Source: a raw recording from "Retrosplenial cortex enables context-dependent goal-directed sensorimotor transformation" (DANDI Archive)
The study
Thirsty head-fixed mice learn to lick for water within 1 s of a 3 ms deflection of one whisker, but only during one of two background noises, alternating every 20 trials; licking after a 10 ms tone is always rewarded. The authors ask how context changes the flow of cortical activity from sensation to movement.

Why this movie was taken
One of many task recordings, not chosen for content. Awake mouse RD054, left dorsal cortex, widefield through cleared skull. GCaMP6f in layer 2/3 excitatory neurons (line inferred): brighter means more population calcium; single cells are not resolved. One dF/F panel, grey scale -2.7% to +6.4%, relative to each pixel's 25th percentile; 0.15 s per frame (15 raw frames averaged), 0-29.85 s; pixels 27.8 µm, enlarged 2x. Anterior right, lateral up, midline along bottom; top right is outside the brain. Approximate atlas positions (% from left, top): whisker S1 (36,42), whisker S2 (34,26), auditory (26,18), tongue/jaw M1 (74,52), whisker M1/M2 (70,81), retrosplenial (43,90). Events: 2.9 s whisker, pink noise (unrewarded), no lick; 11.5 s no-stimulus trial, brown noise (whisker rewarded), lick ~12.5 s, no water; 19.9 s tone, lick ~20.2 s, water; 29.7 s whisker, lick after clip. Other movements are unlisted. No haemodynamic, motion or bleaching correction was applied here, so blood volume and movement may alter brightness.

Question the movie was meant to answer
Does cortical fluorescence change around stimuli and licks, where and when, and does it differ between trials?

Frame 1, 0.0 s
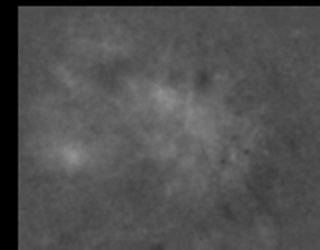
The dorsal cortex of a thirsty, waiting mouse is close to its resting level, with weak, patchy ongoing activity. GCaMP6f reports calcium entering layer 2/3 excitatory neurons as they fire, so each pixel pools many cell bodies, dendrites and axons. From other work, a whisker deflection reaches whisker S1 through brainstem and thalamus. S1 then excites whisker S2 and, through long-range axons, whisker motor cortex; licking engages tongue/jaw motor cortex. The experiment asks whether background noise, which sets whether the whisker touch predicts water, changes how far that sensory signal travels toward movement. The tone, always rewarded, offers a comparison route through auditory cortex.

No listed stimulus has yet arrived in the clip. Most cortex sits near each pixel's low reference, but a modest patch is active just anterior to whisker S1, probably in somatosensory face or limb areas, with a fainter band trailing toward frontal cortex. A separate compact posterior focus probably lies in visual cortex. Whisker motor and retrosplenial areas are quiet, and tongue/jaw M1 shows no clear activation. This uneven pattern may reflect spontaneous activity or small unlisted movements; uncorrected blood volume could also contribute, and one frame cannot separate these.

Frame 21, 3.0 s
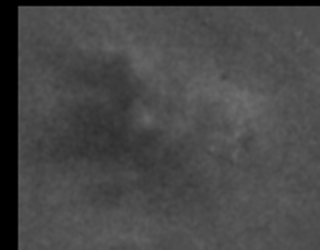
Spontaneous activity moves through posterior cortex before the touch and then subsides. The visual-area focus persists to 0.5 s. By 1.1-1.5 s a broader arc is active between visual cortex and posterior whisker S1, and it fades by 2.5 s. With no listed stimulus yet, this is probably internal fluctuation or unlisted movement.

Posterior and medial cortex then drops sharply by about 1%, beginning at 2.7 s and reaching its low point in the 2.85 s frame that contains the touch. The drop therefore starts before or with the deflection and is probably not its consequence; fewer cells firing, or delayed blood inflow after the earlier activity, could cause it.

At 3.0 s, just after the unrewarded whisker deflection, a small faint focus appears slightly anterior and medial to the nominal whisker S1 site. Touches in another session of this mouse evoke a focus in nearly the same place at this delay, so this is probably the S1 response, although weak. A spot seen at 1.5 s lay about half a millimetre more lateral. Whisker motor cortex shows no clear activation, and the weak frontal-lateral signal was already present at 2.5 s.

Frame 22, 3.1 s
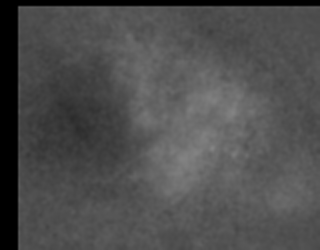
Activity spreads across somatosensory cortex and into frontal cortex within one frame, soon after the unrewarded touch. The focus near whisker S1 persists and broadens, and cortex near the anterior edge of whisker S2 brightens, as expected if the touch recruits S1 and S2. The strongest new activity, however, lies anterior and medial to whisker S1, probably in limb and trunk somatosensory or adjoining motor cortex.

The already active frontal-lateral zone beside tongue/jaw M1 also strengthens, and a weaker patch appears in far anterior medial cortex. The nominal whisker M1/M2 site stays comparatively quiet. A touch signal relayed only through the whisker pathway would not readily explain this pattern; an unlisted body movement, startle or spontaneous wave could add to it. No lick is listed, so frontal activation here need not mean licking.

The rise is probably mostly calcium, since blood volume usually changes more slowly, though movement remains possible. Posterior cortex stays low, its minimum now farther back, so activity redistributes rather than rising everywhere.

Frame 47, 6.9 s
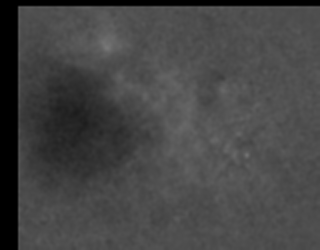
After the unrewarded touch, activity does not settle but keeps shifting between somatosensory and posterior cortex, as expected if ongoing brain state or unlisted movement dominates. At 3.3 s a compact focus lights up at the whisker S2 site, about 0.4 s after the touch, while limb cortex is already fading; a touch relay through S1 to S2 could produce it. By 3.8 s frontal cortex has quietened, while patches near whisker S1, whisker S2 and visual cortex are active. This could include late touch-related firing or whisking, but its breadth argues against a purely whisker-pathway response. S1 then dims and posterior activity lingers.

With no further listed stimulus, anterior face somatosensory cortex activates at 5.1 s, auditory and visual areas at 5.7 s while limb cortex falls, and anterior S1 again at 6.3 s. A focus near auditory cortex recurs, although no tone is listed.

By 6.9 s visual cortex has dropped deeply, about 1.2 s after being active. The similar drop around the touch therefore need not be touch-related; reduced firing and delayed blood inflow both remain plausible. Whisker motor and tongue/jaw areas show no sustained activation.

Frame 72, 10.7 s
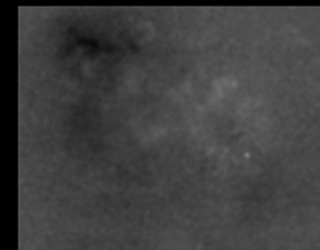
Without a listed stimulus or lick, cortical activity shifts from posterior to frontal areas, showing that motor-area activation need not follow a touch. Visual cortex recovers by 7.5 s while an area near whisker S1 activates, then dims. At 8.7 s a strong focus appears between visual cortex and posterior S1. At 9.0 s S1 and frontal cortex drop together within one frame.

At 9.3-9.5 s two separate foci then ignite, one lateral to tongue/jaw S1 and one at the anterolateral motor site, which in other work supports lick planning (PMC8285666). The whisker M1/M2 site rises about half as much, and edges outside the brain flicker. An unlisted mouth, face or body movement is the likeliest cause, though a spontaneous wave is possible. Activity then fills the limb cortex between them, and by 10.1 s contracts to probable limb motor cortex and fades.

Auditory cortex, active until 9.9 s, begins to drop at 10.1 s and is lowest by 10.7 s. The darkest part is branched like a vessel, favouring blood inflow, though firing that stops could contribute. The noise changes from pink to brown somewhere between 2.9 and 11.5 s, so the switch could have driven some of the auditory activity.

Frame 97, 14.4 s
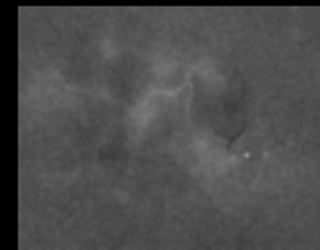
Without a whisker stimulus, the cortex produces another broad activation, so a burst like the one at 3.1 s needs no touch. At 11.3 s a modest frontal band crosses tongue/jaw M1 while posterior and central cortex are low. From 11.8 s limb somatosensory cortex, adjoining motor cortex and tongue/jaw S1 activate strongly, peaking at 12.0-12.2 s. This precedes the lick by 0.3-0.7 s, so it could include preparation to lick, but posture change, arousal or a spontaneous wave is equally possible.

Around the lick the burst collapses instead of growing. Activity contracts to probable limb motor cortex at 12.6 s, and by 12.9 s whisker S1, tongue/jaw S1 and limb cortex have all sunk below baseline, S1 by almost 2% at its darkest. Tongue/jaw M1 shows no clear increase. Synchronous silence, blood inflow after the burst, or both would give this dip and could mask a brief lick response; tissue outside the brain stays still, so a shift is less likely. A second wave at 13.8 s links posterior cortex, whisker S1 and limb motor cortex, weakening by 14.4 s; unrewarded licking or whisking may contribute.

The auditory drop recovers over about a second. Sharp branching lines probably reflect vessels, not neuronal pathways.

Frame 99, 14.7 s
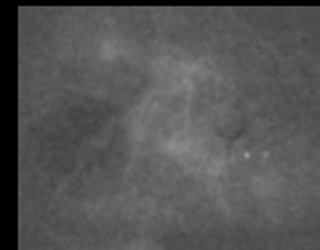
Cortical activity does not end with the wave that was weakening at 14.4 s. It regroups within 0.3 s, away from posterior cortex and across anterior somatosensory and probable limb areas. Limb somatosensory cortex brightens at 14.6 s and stays active at 14.7 s, while face and anterior S1 form a broader, more even active field. The dim cortex just posterior to tongue/jaw M1 recovers, and medial frontal cortex rises slightly. With no listed event, unlisted body or whisker movement, continued licking or a spontaneous wave could drive this.

Between the auditory and whisker S2 sites, a compact focus strengthens at 14.6 s and largely fades by 14.7 s. Its speed suits a brief synchronous calcium transient better than slow blood flow. It precedes the tone, so a focus here need not be tone-evoked; self-made sound or spontaneous firing are possible.

Cortex between visual areas and posterior S1 falls within one frame and remains low, through reduced firing, blood inflow after the earlier wave, or both.

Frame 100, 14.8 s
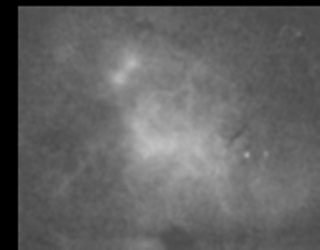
Limb and trunk somatosensory cortex, already active, recruits its neighbours within about 0.15 s, with activity reaching back to the anterior-medial edge of whisker S1 and forward into probable limb motor cortex. GCaMP6f rises across the area as a graded field, probably many layer 2/3 neurons firing together through shared thalamic input and local excitation. The layout resembles the 3.1 s burst, again strongest anterior and medial to whisker S1. Without a listed touch here, that burst looks even less specific to the whisker stimulus.

Two compact foci also appear near whisker S2, slightly anterior and medial to the fading focus beside auditory cortex. S2 can therefore probably activate without the delivered deflection, perhaps through self-generated whisker or body contact.

Tongue/jaw M1 and medial frontal cortex each rise by about 0.8%, roughly half the limb rise. At the same moment a sharply bordered patch at the midline brightens and the tissue outside the brain flickers, so the mouse probably moves; movement or arousal is therefore a likelier trigger than a purely internal wave. The midline change also means part of the medial frontal rise may be vascular or displacement. Its speed makes slow blood inflow an unlikely main cause of the broad rise.

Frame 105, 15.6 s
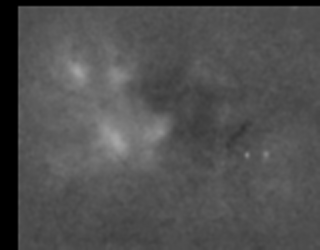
The limb and trunk somatosensory wave peaks at 15.0 s, together with the S2 focus, then collapses, leaving activity in separate posterior-lateral patches. Frontal cortex takes part less strongly: from 14.4 s to the peak the whisker M1/M2 site gains about half as much as limb cortex, and tongue/jaw M1 less than half. The midline patch brightens and fades with the burst, so a small movement or venous change probably adds to the medial part. Coincident S2 and limb activity would suit body contact or movement, though a spontaneous wave remains possible.

As the burst decays, new foci emerge at 15.3 s medial to whisker S1, probably near parietal cortex, and medial to the auditory site. They persist to 15.6 s while S2 fades. Their separate appearance suggests recruitment through long-range connections or shared input more than one continuously travelling front.

Anterior face and limb somatosensory cortex drops below its surroundings between 15.5 and 15.6 s. Synchronous cessation of firing is plausible, with GCaMP6f decaying as calcium clears; blood drawn in by the burst about 0.6 s earlier could deepen the drop.

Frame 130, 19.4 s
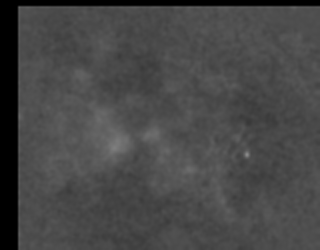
Activity moves from posterior to frontal cortex and then quietens before the tone, giving a low but uneven baseline. Posterior-lateral cortex is still broadly active at 16.2 s when lateral face somatosensory cortex joins in. By 16.8 s the posterior signal has faded, and activity spans frontal cortex, including tongue/jaw M1, without a listed lick. At 17.4 s it is more medial, around probable limb motor cortex. Unlisted orofacial or body movement could drive this, as could a spontaneous wave through long-range connections. Part of the medial signal is probably venous: thin bright lines tapering toward the midline accompany it from about 16.8 s and remain until the end of the interval.

Lateral face cortex and tongue/jaw M1 drop deeply from 17.4 s, lowest at 17.7 s, less than a second after they were active, and recover over the next second. This again fits reduced firing, blood inflow, or both. Meanwhile cortex posterior-medial to whisker S1 reactivates, strongest at 18.0 s, and limb and trunk cortex follows at 18.8 s.

By 19.4 s only small foci remain near whisker S1, auditory cortex is low, and tongue/jaw M1 is still slightly dim. Any later rise there must be judged against possible recovery.

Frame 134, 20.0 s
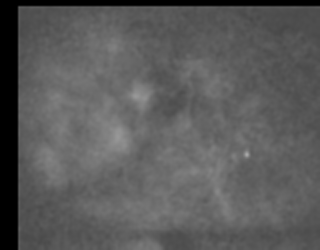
Posterior cortex activates before the tone, so the tone reaches a brain that is already busy. By 19.5 s layer 2/3 activity spreads from the focus posterior-medial to whisker S1 across the cortex between S1 and visual areas. This lasts to 19.8 s, probably through shared input or an unlisted movement.

At 20.0 s, about 0.1 s after the tone, much of the cortex brightens together by about 0.6%. The auditory site rises no more than the rest. A faint focus appears between the auditory and whisker S2 sites, nearer S2, so it is weak evidence for a tone response; arousal or lick preparation could raise the whole field, as the listed lick is still about 0.2 s away, and so could blood or movement. The strengthening spot just anterior to whisker S1 had already emerged at 19.8 s, probably mostly before the tone.

Tongue/jaw M1 rises only as much as its surroundings. The sharply bordered bright and dark patches at the midline near retrosplenial cortex suggest movement or a vessel effect.

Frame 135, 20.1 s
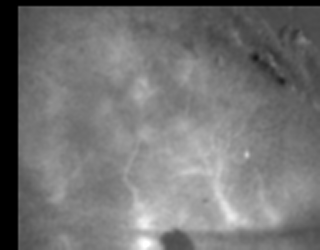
The mouse is probably starting to move toward the spout, because the cortical vessels and tissue outside the brain change together with the cortex. About 0.2 s after the tone, around the listed lick, branching lines converging on the midline brighten sharply. They look like veins draining toward the midline sinus, not axon tracts. Rapid emptying, letting less light be absorbed, could brighten them; in other mice, draining veins lose haemoglobin early at the onset of locomotion (PMC11931294). Displacement could also contribute, as paired bright and dark edges outside the anterior-lateral cortex favour movement.

The broad rise cannot be read as calcium alone. A GFP mouse in the same task, whose marker ignores calcium, shows bright veins and a cortex-wide rise of about 1% at the same delay after a rewarded tone. Here the median rise is larger, about 1.6%, and uneven, strongest in limb cortex and beside the midline, so lick-related or arousal-related firing probably adds to it, especially in limb cortex away from the veins. Tongue/jaw M1 rises close to the average. The auditory site does not exceed the rest of cortex, so no separate tone response is evident, while the spot anterior to whisker S1 persists.

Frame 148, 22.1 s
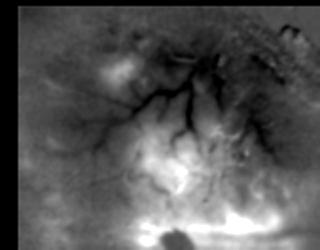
Rewarded drinking, or the movement and arousal around it, probably keeps limb and trunk cortex active while its arteries dilate. A focus appears there at 20.4 s, spreads by 20.7 s, eases at 21.0 s, then rebounds strongly at 21.5-21.8 s before breaking up. This repeated firing outlasts a simple tone response; body movement could contribute. The whisker S2 site follows a similar course without a whisker stimulus and is still bright at 22.1 s.

From about 21.1 s, a branching tree starts to darken, and by 21.5 s it is plain, widest laterally and tapering medially, resembling middle cerebral artery branches. Its onset about 1.2 s after the tone suits blood inflow driven by neuronal activity or arousal, as extra haemoglobin absorbs light. A GFP mouse develops a similar dark tree 2-3 s after its rewarded tone, so the tree needs no calcium change. This strengthens the vascular reading of earlier branched drops. Absorption around tongue/jaw M1 could hide licking-related calcium there.

The bright midline veins persist and intensify for about 2 s. Sustained venous emptying, altered oxygenation or displacement remains possible, obscuring neighbouring whisker motor cortex.

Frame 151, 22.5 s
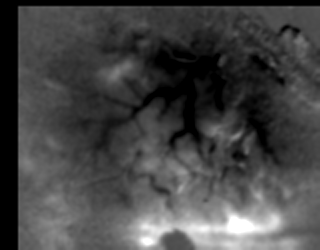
Limb and trunk cortex ends its burst just as the arterial response deepens. The steepest loss of brightness there comes between 22.1 and 22.2 s, while the lateral vessel tree changes much less, so it probably reflects neurons falling quiet and GCaMP6f releasing calcium. The whisker S2 focus dims about one frame later but stays visible, so the two areas may share only part of their drive, perhaps body movement or arousal around drinking.

By 22.4 s the tree is darker and apparently wider, its finer branches stand out within limb cortex, and lateral tissue between branches dims. Probably upstream arteries are dilating and extra blood is filling smaller vessels after the 21.5-21.8 s activity, though clipping at the display floor exaggerates their width. This absorption now deepens the apparent neuronal decline and leaves licking activity in tongue/jaw M1 unreadable.

The midline veins remain bright but begin to ease, so whisker motor cortex beside them still cannot be judged.

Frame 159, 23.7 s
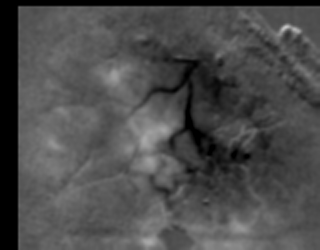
The arterial response reaches its fullest extent and then recedes, while somatosensory cortex becomes active again. Dark branches still thicken within limb cortex at 22.9-23.1 s, after the lateral trunk has stopped growing. They narrow from 23.3 s, the finer lateral ones first, as dilated arteries probably regain tone. Absorption lasts longest around probable limb motor cortex.

Between 23.3 and 23.6 s, cortex anterior and medial to whisker S1 brightens well above its surroundings. This is probably renewed layer 2/3 calcium, perhaps from body movement, although receding blood unmasks part of it. The whisker S2 focus persists throughout, whether limb cortex is quiet or active, so the two areas are not simply driven together.

The midline veins lose most of their brightness between 22.9 and 23.1 s, just as paired edges outside the brain disappear before returning reversed. A shift of the head or brain therefore probably contributed to that brightness. Tongue/jaw M1 regains some brightness without a clear focus, and vessel edges still obscure it.

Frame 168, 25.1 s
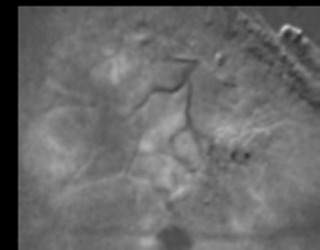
The arteries narrow back toward baseline without reaching it, and the cortex then brightens widely. The recession is not steady: branches around probable limb motor cortex darken slightly again at 24.0 s, while limb somatosensory cortex loses its recent focus, probably as firing falls. From 24.3 s the branches thin, but at 25.1 s the main trunk still keeps nearly half its greatest contrast, about 4 s after it began to darken, so the vessel response is far slower than the calcium bursts.

The largest rise, between 24.6 and 24.9 s, includes limb, posterior and frontal cortex but little change outside the brain. Clearing blood explains part of it, especially frontally, but its speed and reach into visual cortex suggest added layer 2/3 calcium, perhaps from arousal or unlisted movement. The whisker S2 focus persists throughout without a listed touch.

By 25.1 s a patch brightens at the posterior edge of tongue/jaw M1. Licking-related firing is possible, but unmasking as blood leaves and nearby vessel edges prevent that conclusion.

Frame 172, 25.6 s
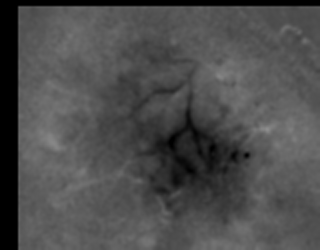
Limb and trunk cortex fires a brief burst, then falls quiet across a much wider territory. At 25.2 s its medial part, probably hindlimb somatosensory and adjoining motor cortex, brightens sharply within one frame as edges outside the brain fade, favouring layer 2/3 calcium over a continuing shift. The burst mostly subsides by 25.4 s, while activity spreads from near whisker S2 to the auditory area without a listed sound or touch.

The steepest fall comes between 25.5 and 25.6 s, reaching from limb motor cortex to whisker S1 and S2, while posterior and far frontal cortex change less. Limb cortex loses about 2% in that single 0.15 s step, more than twice the fastest fall seen there in a calcium-insensitive GFP mouse, so loss of shared drive or local inhibition probably silences these neurons together, letting GCaMP6f calcium clear. The still-dilated branches around limb motor cortex also darken again, so blood inflow after the 24.6-24.9 s rise probably deepens the drop. The patch posterior to tongue/jaw M1 dims, with no clear licking signal.

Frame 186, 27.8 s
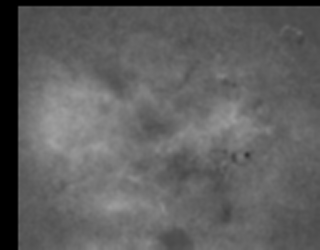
Somatosensory cortex sinks into the deepest dip of the clip and recovers, without any listed stimulus or lick. Dark branches stand out around limb motor cortex at 25.8 s; by 26.0-26.1 s the tissue between them has darkened too, through limb cortex and much of whisker S1, and it stays dark until 26.6 s. Arteries dilating before capillaries fill, after the 24.6-25.2 s activity, would give this order. Synchronous silence probably adds to it, and clipping hides the true depth.

Recovery is abrupt. Between 26.6 and 26.7 s limb cortex and whisker S1 regain well over 1%, a limb somatosensory band brightening across the former core while posterior cortex stays dim, and by 27.0 s most areas have returned. Such speed suggests renewed layer 2/3 calcium as well as clearing blood; only limb motor cortex lags.

By 27.8 s visual cortex is broadly active, with a weaker focus at the posterior-lateral edge of tongue/jaw M1. Unlisted movement or arousal could drive both, so the frontal focus need not mean licking.

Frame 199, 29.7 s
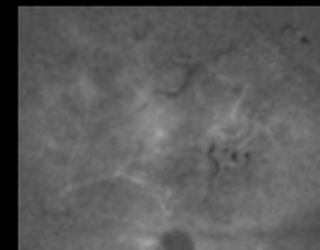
Activity passes from visual cortex into an oblique band through limb somatosensory cortex to the edge of tongue/jaw M1, then gives way to another vascular response before the touch. The band is strong at 28.1-28.4 s as visual cortex fades, then collapses by 28.8 s. Unlisted movement or a spontaneous wave could drive it. The lateral artery begins to darken at 28.4-28.5 s, while the band is still fading, and branches around limb motor cortex follow at 29.1-29.4 s. The later branches could be responding to the band; the lateral artery starts too soon after its peak for that alone, so the earlier visual activity or arousal may have triggered it. Blood then deepens the dip between S1 and tongue/jaw M1.

At 29.7 s, around whisker deflection in what is probably the rewarded context, no clear touch response has emerged. The focus anterior and medial to whisker S1 was already there at 29.6 s, before the touch, so it is probably ongoing activity. Midline veins and edges outside the brain change slightly. Whisker motor cortex and tongue/jaw M1 show no clear new focus; the coming lick lies outside the clip.

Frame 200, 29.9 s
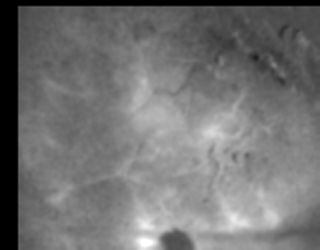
Within about 0.15 s of the touch in the probably rewarded context, sensory and frontal cortex brighten together, probably part layer 2/3 activity and part movement or blood. Foci appear between whisker S1 and S2 and at the anterior edge of S1, close to where touches in another session of this mouse evoke a response, so touch-evoked calcium is likely there.

A strong compact patch also appears at the posterior edge of tongue/jaw M1, and the broad rise spares visual cortex. That selectivity favours calcium, since a GFP mouse brightens visual cortex too at this delay after a rewarded touch. The largest gains, however, lie just medial to the whisker M1/M2 site and near retrosplenial cortex. They taper like the midline veins around the tone-trial lick, edges outside the brain shift with them, and the same GFP mouse shows them without any calcium signal. They are therefore poor evidence for whisker motor cortex.

After the unrewarded touch, frontal cortex rose far less and the midline stayed quiet. The difference fits context letting the signal reach motor areas, and preparation to lick, but equally a movement made only when the mouse is about to lick. One trial each cannot separate these, and the lick itself remains unseen.

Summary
GCaMP6f reports calcium as layer 2/3 excitatory neurons fire. Whisker touch should reach S1, then S2 and motor cortex, but here ongoing activity dominates. Limb and trunk somatosensory cortex bursts repeatedly, often with neighbouring areas, after the unrewarded touch (3.1 s) but also without any touch (11.8-12.2, 14.8-15.0, 25.2 s). Activity also shifts between posterior and frontal cortex (7-10 s, 16-17 s), at 9.3-9.5 s igniting orofacial and anterolateral motor cortex without a listed lick. Unlisted movement, arousal or spontaneous waves are likely drivers.

After the tone (20.0 s), cortex brightens broadly. Around the lick (20.1 s), midline veins and edges outside the brain change too; a GFP mouse in the same task shows both, with a cortex-wide rise of about 1%, so part of this is not calcium. Limb cortex fires again at 21.5-21.8 s as a branching arterial tree, visible from 21.1 s, darkens, probably dilating and absorbing light. It is fullest near 23 s, keeps nearly half its contrast at 25.1 s and is gone by about 27 s. A wide dip at 25.6-26.6 s probably combines blood with sudden reduced firing. At 29.9 s, after the last touch, sensory and frontal areas brighten together.

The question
Partly. Fluorescence changes around stimuli and licks, and the trials differ. After unrewarded touch, a weak focus appears near S1 (3.0 s), where touches in another session of this mouse also peak, then S2 (3.3 s), while the strongest rise is anterior and medial to S1 and whisker M1/M2 stays comparatively quiet. After the probably rewarded touch, S1/S2, the edge of tongue/jaw M1 and medial frontal cortex brighten (29.9 s). The tone trial shows a broad rise in which the auditory site does not stand out (20.0-20.1 s). The unrewarded lick comes as a burst collapses into a wide dip (12.0-12.9 s), with no clear tongue/jaw M1 increase. Similar bursts without stimuli, single trials, vessels and movement prevent attributing these differences to context, and the last lick is unseen.

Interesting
1. One lateral arterial branch is bright at 11.7-14.4 s and dark at 23.7 s. It may narrow and dilate with arousal as well as local firing; later darkenings (25.8, 28.4 s) follow no listed reward. I am fairly sure it is a vessel, less sure of the cause. Green reflectance imaging with pupil tracking would test this.

2. A focus near whisker S2 recurs without delivered touch (14.8-15.0 s, 20.4-25.4 s). S2 could respond to self-generated contact or share drive with limb cortex. Moderate confidence that it is calcium, low on cause. Whisker and body video, then whisker trimming, would separate these.

3. Midline veins brighten around the tone-trial lick (20.1 s), and similar tapering patches appear after the last touch (29.9 s), but not around the unrewarded lick (12.5 s). The GFP mouse shows them too, so they do not need calcium. Movement before licking could shift the brain or empty veins, as at the onset of locomotion (PMC11931294), and mimic motor-cortex recruitment. High confidence that they are not purely neuronal, moderate on the cause. Calcium-independent excitation in the same mice, with registration and body video, would separate these.

